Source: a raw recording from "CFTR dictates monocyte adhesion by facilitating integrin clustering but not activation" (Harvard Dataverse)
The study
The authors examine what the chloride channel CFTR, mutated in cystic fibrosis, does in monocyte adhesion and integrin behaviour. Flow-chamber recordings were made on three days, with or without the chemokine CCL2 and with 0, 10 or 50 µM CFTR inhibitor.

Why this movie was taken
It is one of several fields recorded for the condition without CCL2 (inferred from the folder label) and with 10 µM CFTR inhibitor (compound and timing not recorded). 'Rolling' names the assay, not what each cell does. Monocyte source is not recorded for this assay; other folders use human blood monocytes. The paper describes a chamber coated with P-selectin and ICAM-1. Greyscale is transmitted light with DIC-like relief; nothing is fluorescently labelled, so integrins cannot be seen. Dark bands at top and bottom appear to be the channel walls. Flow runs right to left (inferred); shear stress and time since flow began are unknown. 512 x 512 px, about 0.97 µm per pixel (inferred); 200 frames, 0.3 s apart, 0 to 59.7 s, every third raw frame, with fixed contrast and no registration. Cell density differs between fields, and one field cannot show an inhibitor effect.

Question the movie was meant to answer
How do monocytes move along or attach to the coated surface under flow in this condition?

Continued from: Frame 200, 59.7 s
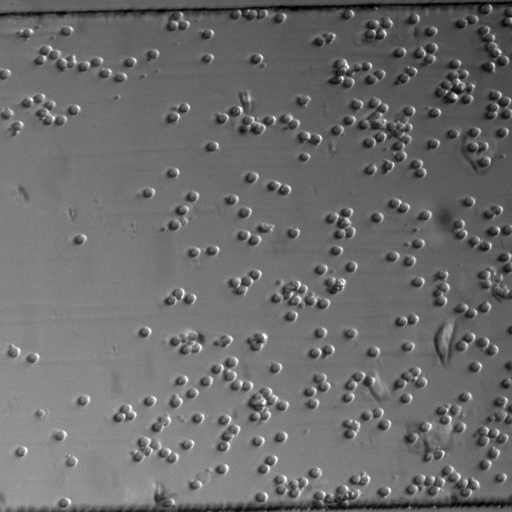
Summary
P-selectin is known to catch PSGL-1 through short-lived bonds, letting monocytes roll, whereas firm arrest on ICAM-1 usually needs activated β2 integrins. Over the minute, captured cells accumulated, especially upstream, nearly doubling from about 170 to 320. From 0 to 7.5 s, stationary, slowly rolling and released cells already coexisted. Throughout, isolated rollers mostly made 1-5 µm/s, typically about 2 µm/s, with a few near 10 µm/s, and roughly 40% of isolated cells barely moved within any few-second interval.

Groups behaved differently, probably because shared drag overloaded a few floor bonds. A raft of about 15 cells tore off around 21 s, surged past 100 µm/s, almost stalled at 23.1 s, then broke away for good. Smaller groups broke free and were often recaptured (13-17, 30-31 and 54-56 s), though many captures proved temporary. Flattened material delayed cells by obstruction, notably at 40 and 49 s. The best-held cells became anchors: one withstood collisions and departures at 35-36 s, another at 43-44 s. At 59.7 s, groups were still forming and releasing, while several single cells stayed fixed and round. No clear spreading or crawling appeared.

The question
Partly answered. Without added CCL2 and with 10 µM inhibitor, monocytes roll slowly, stop against neighbours or obstacles, detach in groups and are recaptured, while a minority hold position. Comparing 0.0, 23.1, 34.2, 50.4 and 59.7 s shows several round singles at the same sites and others progressing downstream; 20.1-23.7 s shows group release, and 26.1-28.8 s shows probable recapture without contact.

The movie cannot show whether fixed cells use integrin or dense selectin bonds, whether cells crawl over longer periods, or what CFTR contributes. One field of the same day without inhibitor also has rollers near 2 µm/s beside stationary cells, so this mixture is not peculiar to the inhibitor; a single pair of fields says nothing about its size of effect. That needs matched fields with 0 and 50 µM, with and without CCL2, at known shear and cell density.

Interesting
1. A faint, ghost-like cell near the lower wall travels about 160 µm, averaging 2.7 µm/s, close to its intact neighbours, though roughly 35 µm of this came in one burst near 18 s as a group swept past. Rolling may need surface ligand but little internal activity. Its identity across frames is fairly sure, its damage less so. Test with a viability dye and fixed cells, with and without PSGL-1 blockade.

2. Rafts keep their neighbours after losing the floor, so cell-cell adhesion can outlast floor adhesion. I am confident of the cohesion, not its cause: L-selectin with PSGL-1 (which can join leukocytes to each other, PMC5437312), debris or prior aggregation. Test by blocking L-selectin, treating with DNase, and filtering or diluting the cells.

3. Some singles resist drag and collisions while staying round, so lasting adhesion need not involve visible spreading. In neutrophils, P-selectin alone can activate β2 integrins near PSGL-1 within a second (PMC9692129), so arrest without CCL2 is plausible; basal integrin activity, dense selectin bonds or sticky coating defects could also explain it. The persistence is clear; the mechanism is a guess. Test with β2-integrin or ICAM-1 blockade, P-selectin-only and uncoated floors, activation-reporting antibodies, and repeat runs checking whether the same sites hold cells.

